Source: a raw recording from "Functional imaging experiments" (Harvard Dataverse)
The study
27 tethered Drosophila express GCaMP6s and tdTomato in one mushroom body output neuron type (MBON03, MBON04 or MBON22). Each is recorded by two-photon microscopy in five 5-minute trials: alone, before, during, and 1 h and 2 h after a second fly enters the arena. The alone trial is each fly's control.

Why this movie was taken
It is epoch 2 of 5 ("before") for one adult female, head-fixed on an air-supported ball and single-housed (inferred from "iso"); the second fly is in a waiting room, out of sight. Neurites of MBON04 (MBON-beta'2mp-bilateral) are shown in one plane as three panels of one field: top, green, GCaMP6s (calcium); middle, dF/F, black (0 or less) through purple and orange to pale yellow (2 or more), F0 being each pixel's 20th percentile; bottom, magenta, tdTomato (calcium-insensitive). There are 300 frames, 1.00 s apart, each the mean of 8 raw frames, aligned and smoothed; 0.311 µm/pixel. There is no timed stimulus, and walking is not shown. Focal drift, deformation and bleaching are uncorrected, so changes shared with tdTomato may not be calcium. The authors excluded the first minute because laser onset appeared to affect fluorescence.

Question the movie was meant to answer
What is MBON04 activity like, over time and across its neurites, while the second fly is out of sight?

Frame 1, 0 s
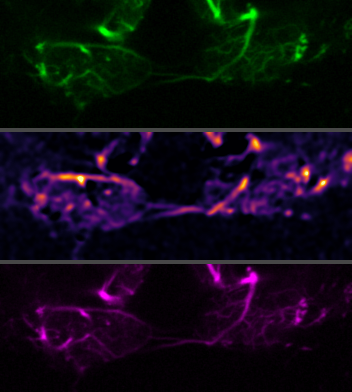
MBON04 is a mushroom body output neuron type, and its neurites are seen here in both hemispheres, joined by thin processes crossing the midline. From other work, it is glutamatergic, with one cell per hemisphere: its dendrites arborize only sparsely in the β'2mp zone of the medial lobe, where dopamine can reweight Kenyon cell synapses, and each cell sends dense axons to both hemispheres [PMC4273437]. Activating the glutamatergic MBON group that includes it promotes avoidance [PMC4273436]. Much of the fine arbor could therefore be axonal, but one plane does not let me assign each branch as dendrite or axon. The experiment probes how active these neurites are in a single-housed female before she meets the other fly, with any changes expected to be spontaneous or driven by her own behaviour or unseen cues.

At the start, GCaMP6s sits above its low baseline across much of the arbor: strongest in one long branch, in part of a thick neurite of the opposite hemisphere and in some lateral varicosities, moderate in the crossing processes and weak in the fine mesh. That could be elevated resting calcium, but this is laser onset, within the minute the authors excluded, and less bleaching would also raise it. The thick neurite is labelled by both proteins yet near or below baseline in its upper part, so slight displacement probably contributes to the patchiness.

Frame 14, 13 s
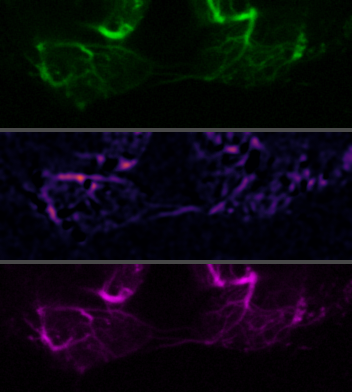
The brain shifts relative to the imaging plane between 12 and 13 s, so the sudden drop in dF/F cannot be read as MBON04 falling silent. Both GCaMP6s and calcium-insensitive tdTomato change their anatomy together: the thick neurite's lower stretch toward the midline fades while side branches appear near its upper end, and in the other hemisphere a curved neurite fills in near the midline. A body or proboscis movement could do this, but none is visible here.

Before that, two processes overlap. The hot spots dip after 3 s and peak near 12 s largely because the tissue slides: the long branch brightens in tdTomato too. The fine mesh does the opposite. Its GCaMP6s rises slightly in the first second, then falls steadily in both hemispheres, losing about 15 to 20% relative to tdTomato by 12 s while the layout hardly changes.

The opening hot-spot map therefore mostly reflects branches lying better in focus than during their F0 periods, but the mesh decline supports a GCaMP6s elevation at scan onset. Calcium raised by light or arousal and then subsiding, or a change in the reporter itself, could each cause it; bleaching alone would not give the brief initial rise. All of this falls in the excluded minute.

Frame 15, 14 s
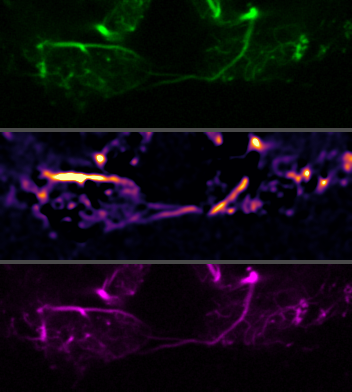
The brain springs back to roughly its earlier position within one second, so the leap in dF/F is mainly anatomy returning to the plane rather than a burst of MBON04 firing. tdTomato, which cannot sense calcium, makes the same switch: the long branch brightens, the thick neurite of the other hemisphere regains its continuous lower stretch toward the midline and loses side branches at its upper end, and the curved neurite near the midline shrinks to a compact spot. The pattern of strong dF/F again resembles that before the shift, as expected if those branches lay out of focus during much of their F0 periods.

Such quick reversal argues against slow focal drift and fits a brief movement of the fly, perhaps of the proboscis or abdomen, though neither is seen. The midline-crossing processes keep their position and brighten modestly in GCaMP6s, but tdTomato also strengthens there, so a small calcium rise is possible but cannot be separated from refocusing.

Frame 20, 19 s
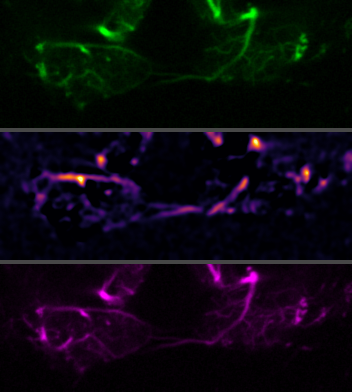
MBON04's neurites keep sliding through the imaging plane as the brain moves, and no separate calcium event is needed to explain this interval. At 15 s the long branch and the fine mesh below it jump in dF/F, but tdTomato also brightens in that branch and reveals different mesh twigs, while the thick neurite of the opposite hemisphere thins and loses its continuity. The 14 s layout is back by 16 s. By 17 to 18 s the tissue has moved the other way: the thick neurite and its side branches strengthen in both proteins, the curved neurite near the midline fills in again, and the long branch dims. At 19 s it shifts slightly back.

My 14 s note called that change a return to position; it now looks like part of a larger swing that peaked at 15 s. Repeated to-and-fro movement suggests body or proboscis activity, though neither is visible. The midline-crossing processes vary less in dF/F, leaving room for only a small hidden calcium change.

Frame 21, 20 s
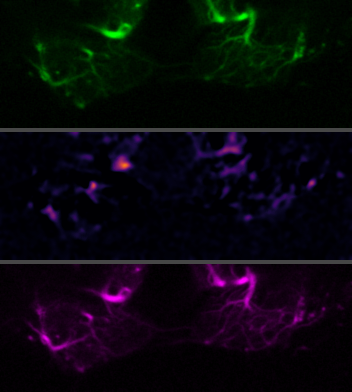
The brain lurches again within one second, carrying much of MBON04's long branch and midline-crossing processes out of the plane, so their loss of dF/F is not evidence that the neurons fell silent. tdTomato shows the same rearrangement: the long branch vanishes, the thick neurite of the opposite hemisphere keeps only its upper stem, now fanning into side branches and a rich mesh, and the curved neurite near the midline fills in. This extends the 17 to 18 s displacement and closely resembles the 13 s layout, so the tissue probably moves between recurring positions, as body or proboscis movements might cause.

The crossing processes now dim strongly in both proteins, so my 19 s view of them as relatively steady no longer holds. The newly exposed mesh is only modestly above baseline. Perhaps this layout is common later and sets much of F0 there, or calcium is low; a small true fall could be hidden.

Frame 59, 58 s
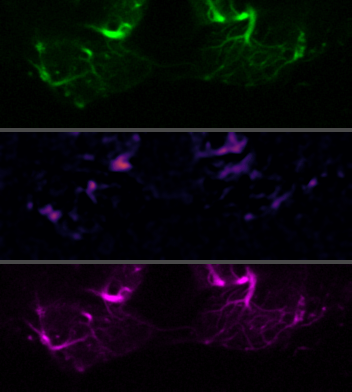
MBON04 gives the first calcium fluctuations that stand apart from brain movement, modest and seen in both hemispheres. tdTomato keeps the usual layout for most of this interval, the thick neurite's upper stem, side branches and mesh, which supports my guess that this position sets much of F0.

The mesh below the thick neurite is weakly raised around 23 to 27 s. From 29 to 35 s GCaMP6s rises across the mesh of both hemispheres, by roughly 10 to 20% relative to tdTomato, stays up to 37 s and is down again by 41 s. A second rise fills both meshes at 50 to 51 s; it fades within about two seconds below the thick neurite but over about six seconds in the other hemisphere. tdTomato in the mesh barely changes, so calcium is the likelier cause. Each MBON04 cell sends axons to both sides, so a bilateral rise is expected even from one cell, while the unequal decay suggests the two cells or their branches are not locked together. Kenyon cell drive is a guess.

Between them, at 46 to 48 s, the brain is displaced: hot spots flare on the thick neurites as the anatomy shifts in both proteins, with no rise in the mesh. By 58 s activity is low. All of this is within the excluded minute.

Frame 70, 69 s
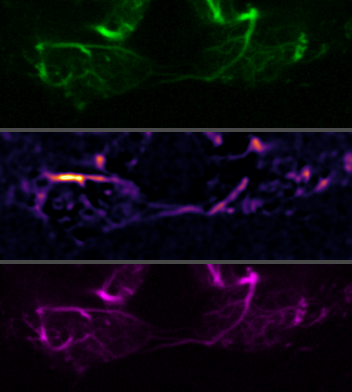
MBON04 remains in its low-activity state through most of this interval, and both dF/F jumps are better explained by brain movement than by firing. At 62 s the arbor shifts briefly: fine branches blur and fade in GCaMP6s and tdTomato alike, while thick neurites near the midline light up in dF/F. As it returns at 63 s the mesh is slightly raised on both sides, which may be a small calcium rise. By 64 s the usual layout is back, and it holds to 68 s with weak, stable dF/F, the clearest sign yet of little calcium activity here.

By 69 s the tissue has moved to a different position. The long branch, the thick neurite's lower stretch and the midline-crossing processes reappear in tdTomato too, recreating much of the opening layout. They score high probably because they lie out of plane during their F0 periods. The mesh, however, does not regain its opening level: relative to tdTomato its GCaMP6s is about 14% lower than at 0 s. Position therefore explains the bright branches, but not the early mesh elevation, for which laser onset remains a plausible cause. Body or proboscis movement remains a guess.

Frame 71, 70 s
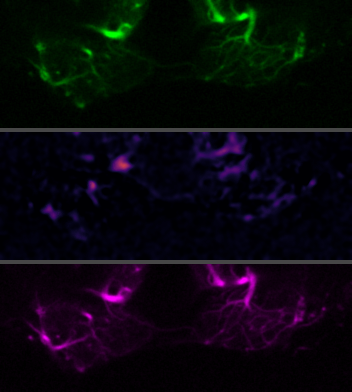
MBON04's brain tissue snaps back within one second from the brief excursion at 69 s, so the collapse in dF/F marks branches leaving the plane rather than the neurons falling silent. tdTomato loses the same structures as GCaMP6s: the long branch breaks down to a few spots, and the opposite thick neurite loses its lower stretch together with the lower midline-crossing process, keeping its upper stem, side branches and mesh as in the usual layout. GCaMP6s also tends to decay over a second or more in other work, so near-complete loss this fast fits movement better than falling calcium.

Weak dF/F remains along the stem's side branches, the lateral mesh and the curved neurite near the midline. tdTomato is also strong in these side branches and the curved neurite, so a slight offset from the usual position probably explains much of it, though a small calcium rise in the mesh is possible. The speed of the return again favours a short body or proboscis movement, unseen here, over slow drift.

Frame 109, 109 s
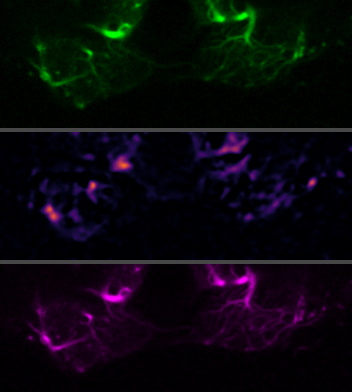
MBON04 now shows real calcium fluctuations, small and shared by both hemispheres. Mesh and lateral varicosities strengthen together around 76 to 77 s, again weakly at 80 and 85 to 86 s, around 92 to 93 s, and most strongly from 101 to 106 s, with low points near 83 and 97 to 99 s. In the last rise GCaMP6s gains about 15 to 20% within five seconds while tdTomato in the same mesh changes by about 1%, and the layout is nearly the same before and after, so movement cannot account for it. The mesh below the thick neurite rises more than the opposite one. Bilateral axons from each cell could spread one signal to both sides, and shared Kenyon cell drive or behavioural state could add to it; neither is seen here.

The thick-neurite hot spots follow another rule. They flare at 74 to 75 s, fade at 77 s, weaken from 96 to 99 s and from 102 to 104 s, and return at 100 to 101 s and again by 109 s, as the tissue alternates between slightly different positions that tdTomato also shows. That supports my 70 s offset explanation for the thick neurites, but it does not cover the lateral varicosities, which follow the mesh.

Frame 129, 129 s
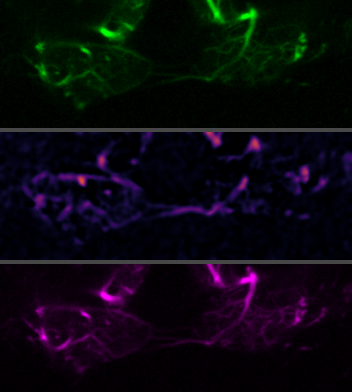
MBON04 has a bilateral calcium rise around 116 to 118 s, followed by a second that favours one hemisphere, before brain movement dominates at 129 s. At 116 s dF/F runs along the thick neurite's stem, through its mesh and into the opposite hemisphere, about 7% above the preceding level relative to tdTomato, which keeps nearly the same layout. It eases by 119 to 120 s. From 121 to 126 s the mesh and lateral varicosities of the long branch's hemisphere rise again by up to about 10%, while the other side rises little. Unequal drive to the two MBON04 cells, or unequal input to the branches on each side, could produce this; shared Kenyon cell drive or behavioural state remains a guess. The mesh then falls on both sides from 127 s.

By 129 s the tissue has shifted into a layout like those at 0 and 69 s. tdTomato also regains the long branch and the thick neurite's lower stretch, which continues into the crossing process, so their stronger dF/F mainly reflects neurites entering the plane.

Hot spots on the thick neurites and lateral neurites fade together after 114 s and partly return by 125 to 126 s, so position affects the sharpest spots, although the varicosities also carry the mesh's calcium rise.

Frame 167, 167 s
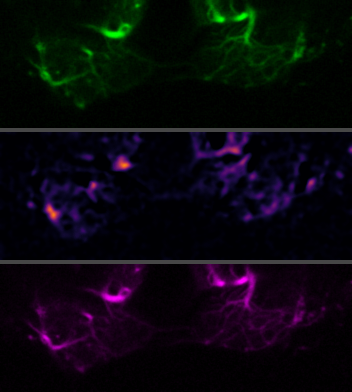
MBON04 gives two clear bilateral calcium rises here, on either side of a quieter stretch. By 131 s the brain has left the 129 s excursion: tdTomato loses the thick neurite's lower stretch and its link to the crossing process, so the fading dF/F there need not mean falling calcium. The mesh is low at 131 to 132 s. By 136 to 139 s it fills with GCaMP6s in both hemispheres, about 20% above that low relative to tdTomato, with only a brief offset at 135 s. It eases to 148 s, with a small further rise at 155 s and a low at 158 to 159 s.

The stronger event follows. From 159 to 162 s GCaMP6s climbs by more than a fifth across both meshes, the stem and the lateral neurites, while tdTomato changes by only 1 to 2% and keeps the same layout. This is the best evidence so far that MBON04 calcium rises without movement. A fast rise and a gradual decline over the next seconds fit a burst of extra activity that tapers, perhaps from Kenyon cell drive.

At 167 s hot spots on the curved neurite, thick-neurite branches and lateral neurites repeat the 135 s map. Such fixed repetition fits a recurring brain position, while the mesh signal around them is still raised by calcium.

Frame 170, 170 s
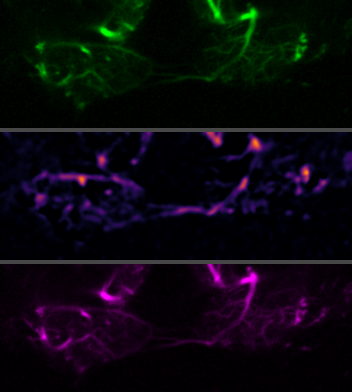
MBON04's neurites are carried through the imaging plane over about three seconds, so the rise in dF/F along the long branch and midline-crossing processes needs no burst of firing. At 168 s the earlier hot spots weaken and the lower crossing process emerges. By 169 s the long branch and the thick neurite's lower stretch follow, and both strengthen by 170 s as the mesh thins. tdTomato gains the same neurites in step, recreating the layout of 0, 69 and 129 s. This passage is more gradual than the one-second lurches, perhaps reflecting a slower body or proboscis movement, neither seen here.

Under the movement, MBON04 calcium is still coming down from its 162 s peak. At 168 s weak dF/F fills the mesh in both hemispheres, and relative to tdTomato its GCaMP6s is about 10% above the level before that rise; it then declines smoothly to 170 s. The mesh signal is thus the tail of the earlier event rather than a product of the intermediate position. The decline lasts longer than GCaMP6s usually needs after brief activity in other neurons, with half-decays of roughly 0.4 to 1.8 s [PMC4177405], so the underlying activity probably wanes over several seconds.

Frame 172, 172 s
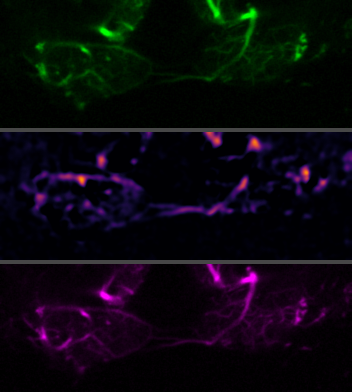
MBON04's brain tissue now rests in the displaced position reached at 170 s, and the neurons show no burst there. The long branch, the thick neurite's lower stretch and the midline-crossing processes stay in view in both GCaMP6s and tdTomato, and their raised dF/F barely changes. Unlike the excursion at 69 s, which reversed within a second, this one lasts at least two seconds, so the movement or posture behind it, unseen here, is probably being held.

With position nearly fixed, a small change stands out: dF/F fades slightly in the mesh below the long branch and along the thick neurite's stem, while the hot spots persist. GCaMP6s in the mesh falls a little more than tdTomato on both sides, by about 2 to 4%, continuing the decline under way since the 162 s rise. The fade is therefore probably the last of that calcium signal subsiding. It is small enough that a slight further movement could contribute.

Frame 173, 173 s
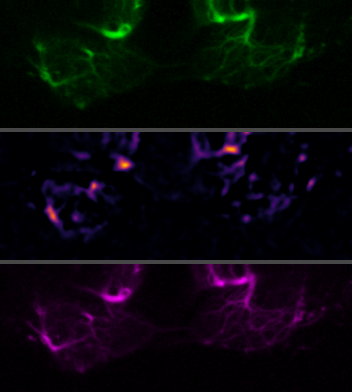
MBON04's brain tissue drops out of its held position within one second, so the vanishing dF/F in the long branch and midline-crossing processes again reflects branches leaving the plane, not neurons falling silent. tdTomato loses the same long branch and the thick neurite's lower stretch, while the upper stem fans into side branches, its link toward the midline fills in and the curved neurite shows a loop. The hot spots on these thick neurites therefore need no firing, and resemble those described at 135 and 167 s.

The excursion built over about three seconds, held for about two and ended within one, perhaps a slow body or proboscis movement followed by quick release, though neither is seen. The mesh is well exposed in both proteins yet has only patchy, weak dF/F, and its GCaMP6s keeps the same ratio to tdTomato as one second earlier. Because GCaMP6s decays slowly, a strong burst just before would probably have left more signal, which argues against large hidden activity.

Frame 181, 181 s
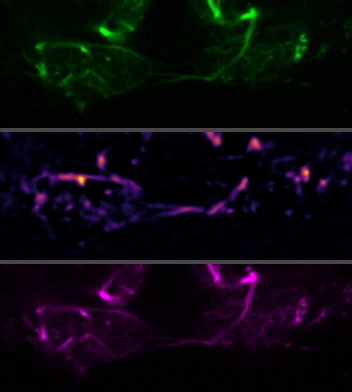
MBON04's brain tissue first settles after the release at 173 s and then begins another slow excursion, with no clear burst of firing. The hot spots on the curved and thick neurites fade through 174 s and are nearly gone by 176 s. That pace could match GCaMP6s decay, but the loop on the curved neurite also changes in tdTomato, so the tissue probably overshot its usual position and relaxed back.

At 176 s, weak dF/F appears in both hemispheres and faintly in the crossing process, then declines by 177 s. Relative to tdTomato the mesh does not rise at any point, only drifting down a few percent, so the change is better explained by slight displacement, and MBON04 calcium looks low and steady.

From 178 to 181 s, the long branch, the thick neurite's lower stretch and the crossing processes emerge and strengthen in both proteins, while the mesh beside that neurite stays mostly dark in dF/F. An arbor-wide calcium rise should have reached the mesh too. A second gradual build within about ten seconds suggests a repeated body or proboscis movement, unseen here.

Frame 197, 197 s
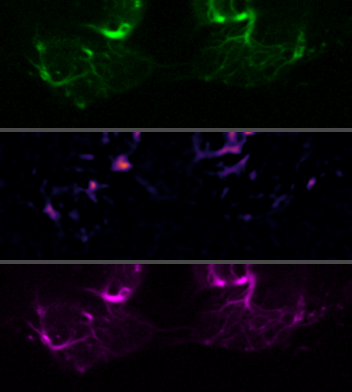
MBON04 stays quiet while its brain tissue leaves and re-enters the displaced position, holds it, then swings past the usual layout. By 183 to 184 s the long branch, the thick neurite's lower stretch and the crossing processes have weakened in both proteins and dF/F is nearly flat; at 185 s the tissue briefly overshoots, lighting the curved neurite and the side branches. The excursion neurites re-emerge at 186 s and are strong by 187 to 188 s. The dF/F map then stays almost unchanged to 195 s, nearly repeating 181 s. By 197 s the loop on the curved neurite and the thick neurite's side branches fill in, much as at 173 s.

This second build, hold and release suggests a repeated body or proboscis movement, unseen here. Through all of it GCaMP6s in the mesh holds nearly the same ratio to tdTomato, within a few percent on both sides, so MBON04 calcium is low and steady. At 186 s the crossing process emerges while the mesh beside the thick neurite stays mostly dark, unlike at 168 s, which confirms that an intermediate position alone does not fill the mesh.

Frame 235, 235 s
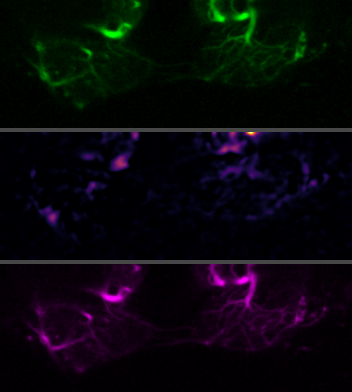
MBON04 stays quiet while its brain is displaced again and again, and shows a small calcium rise only once this stops. The long branch, the thick neurite's lower stretch and the crossing processes enter the plane three times, at about 198 to 203, 206 to 212 and 215 to 220 s, in tdTomato as well as GCaMP6s. Each time they leave again, and at 204 and 214 s the tissue overshoots, filling in the curved neurite's loop and the side branches. Such cycles of build, hold and release every 7 to 12 s suggest a repeated body or proboscis movement, unseen here. GCaMP6s in the mesh keeps its ratio to tdTomato within a few percent through the cycles.

At 221 to 222 s a larger displacement blurs the fine branches, and at 222 s a curved band spans the midline between the two hemispheres' thick neurites. It appears faintly in tdTomato too, so its strong dF/F probably reflects tissue rarely in this plane over a low F0. This resembles the shift at 62 s. Weaker excursions follow around 225 and 229 to 230 s, with overshoots at 227 to 228 and 231 s.

From 231 s GCaMP6s in both meshes steps up by roughly 5 to 10% relative to tdTomato and stays up to 235 s, more plausibly calcium than refocusing because earlier overshoots did not raise it.

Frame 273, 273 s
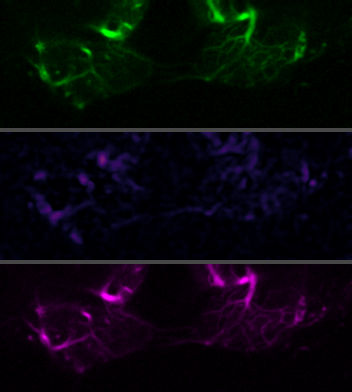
MBON04 now gives a run of calcium rises, separated by quiet seconds. The first is brief: at 237 s GCaMP6s strengthens across both meshes and is gone by 239 s. Activity is then sparse from 240 to 250 s. Both meshes rise again from 252 to 257 s, to about 15 to 20% above that quiet level relative to tdTomato, fall by 260 s, and climb once more through 263 to 264 s to a peak at 268 s, filling the mesh below the thick neurite, its lateral rim and the opposite arbor. By 271 s they have dropped by about 14%, with a smaller rise at 272 to 273 s. tdTomato keeps nearly the same layout from 260 to 273 s, without the long branch seen in excursions, so calcium is the best explanation. Each MBON04 cell's axons reach both hemispheres, which could help the two sides rise together; Kenyon cell drive or behavioural state as the trigger remains a guess. Falls completed in two or three seconds are compatible with short bouts of extra activity read out by GCaMP6s.

The hot spots on the thick neurites behave differently. They flare for about a second at 252 and 262 s, when the long branch also dims in tdTomato, and fade between, so they mark brief offsets of the tissue rather than these calcium rises.

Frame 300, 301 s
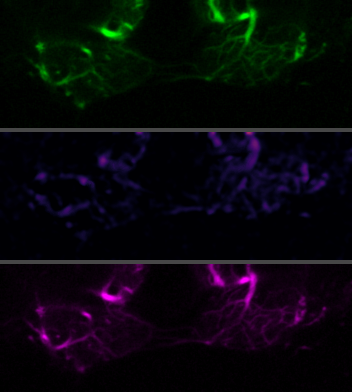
MBON04 calcium rises slowly in both hemispheres to a peak around 291 to 293 s, falls away, and is rising again as the trial ends. A short rise at 275 s subsides by 280 to 283 s. From 284 s GCaMP6s then climbs in both meshes, reaching about 15% above that low relative to tdTomato by 292 s. The climb continues through brief positional offsets at 285 and 288 s, when strong spots on the curved and thick neurites appear and the crossing process is lost, so movement does not produce it, although the crossing process's later return means refocusing sharpens some branches near 293 s.

The decline supports this: from 293 to 299 s the mesh loses all of that gain on both sides while the crossing process remains and tdTomato keeps nearly the same layout, as falling calcium predicts. In the last two seconds both meshes rise again by about 10%, more strongly around the thick neurite's stem, so the trial ends during an unfinished, slightly uneven rise.

Across the trial, MBON04 shows modest, intermittent calcium rises of about 10 to 25%, usually shared by both hemispheres, with no large burst before the second fly enters; brain movement accounts for most strong dF/F changes. Bilateral axons help explain the sharing; Kenyon cell drive or behavioural state as the trigger remains a guess.

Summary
MBON04 has sparse dendrites in the β'2mp zone, where dopamine can reweight Kenyon cell synapses, and each cell sends dense axons to both hemispheres [PMC4273437]. Here its neurites occupy both hemispheres, linked by thin midline-crossing processes.

MBON04 showed no large burst. Brain movement explains most strong dF/F changes, because tdTomato exchanged the same branches: lurches at 12 to 20 s, shifts at 46 to 48, 62 and 69 s, slower excursions around 129 and 168 to 173 s, then repeated cycles of build, hold and release to about 231 s, with a larger displacement at 221 to 222 s.

The fine mesh tells a different story. Its GCaMP6s rose relative to tdTomato by about 10 to 25%, mostly on both sides, around 35, 50, 77, 103, 116, 139, 162, 237, 257, 268 and 292 s, and again at the very end. Several rises came with almost no change in tdTomato, and large displacements shifted this ratio by only about 5%, so calcium is the likely cause. From about 175 to 230 s it stayed flat.

In the first 20 s the mesh lost about a fifth of its GCaMP6s relative to tdTomato. The same fly's alone and second-fly-entry trials begin with a similar fall, so it is tied to scan onset.

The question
The movie answers it partly. While the second fly is out of sight, MBON04 calcium fluctuates modestly on a low background, as rises lasting a few to about ten seconds, with a quiet stretch near 175 to 230 s. The clearest is at 159 to 162 s, when GCaMP6s climbed by more than a fifth in both hemispheres with tdTomato almost unchanged. dF/F and ratios measure only change, not absolute calcium or firing, and tdTomato fades over the trial, so slow trends are not interpretable.

Across neurites, mesh, stem and lateral varicosities rise together. The hemispheres are strongly correlated (about 0.86 after the first minute) but not identical: around 124 s the long branch's side rose more, around 103 s the other. The long branch, the brightest spots on thick neurites and the crossing processes mostly report position.

In this fly's alone trial the mesh fluctuated over a similar range, about 20%, with similar correlation between sides. Nothing here therefore suggests that the unseen fly changes MBON04 activity, though one fly and one plane cannot settle it.

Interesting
1. The mesh starts high and falls within 20 s, in all three trials compared. It rises slightly in the first second, which bleaching alone would not do. A response to laser light, arousal, or reporter photophysics could explain it; I am confident of the decline, not of the cause. Test: vary laser power and delay, and express calcium-insensitive GFP.

2. Mesh calcium was flattest, from about 175 to 230 s, while the brain was being displaced every 7 to 12 s, and rises resumed at about 231 s as the cycles stopped. A repeated proboscis, abdominal or postural movement might coincide with quiet MBON04. I am confident of both patterns, but one episode cannot show a link. Test: film the body in synchrony, immobilise the proboscis, and image volumes to track depth.

3. Rises are mostly bilateral but sometimes unequal. Axons from each cell to both sides could share the signal, with unequal input to the two cells adding the differences; common Kenyon cell or dopaminergic drive is an alternative. My confidence is moderate for the pattern, low for the mechanism. Test: label and silence one MBON04 cell, image its axons on both sides, and correlate them with walking and with Kenyon cell silencing.

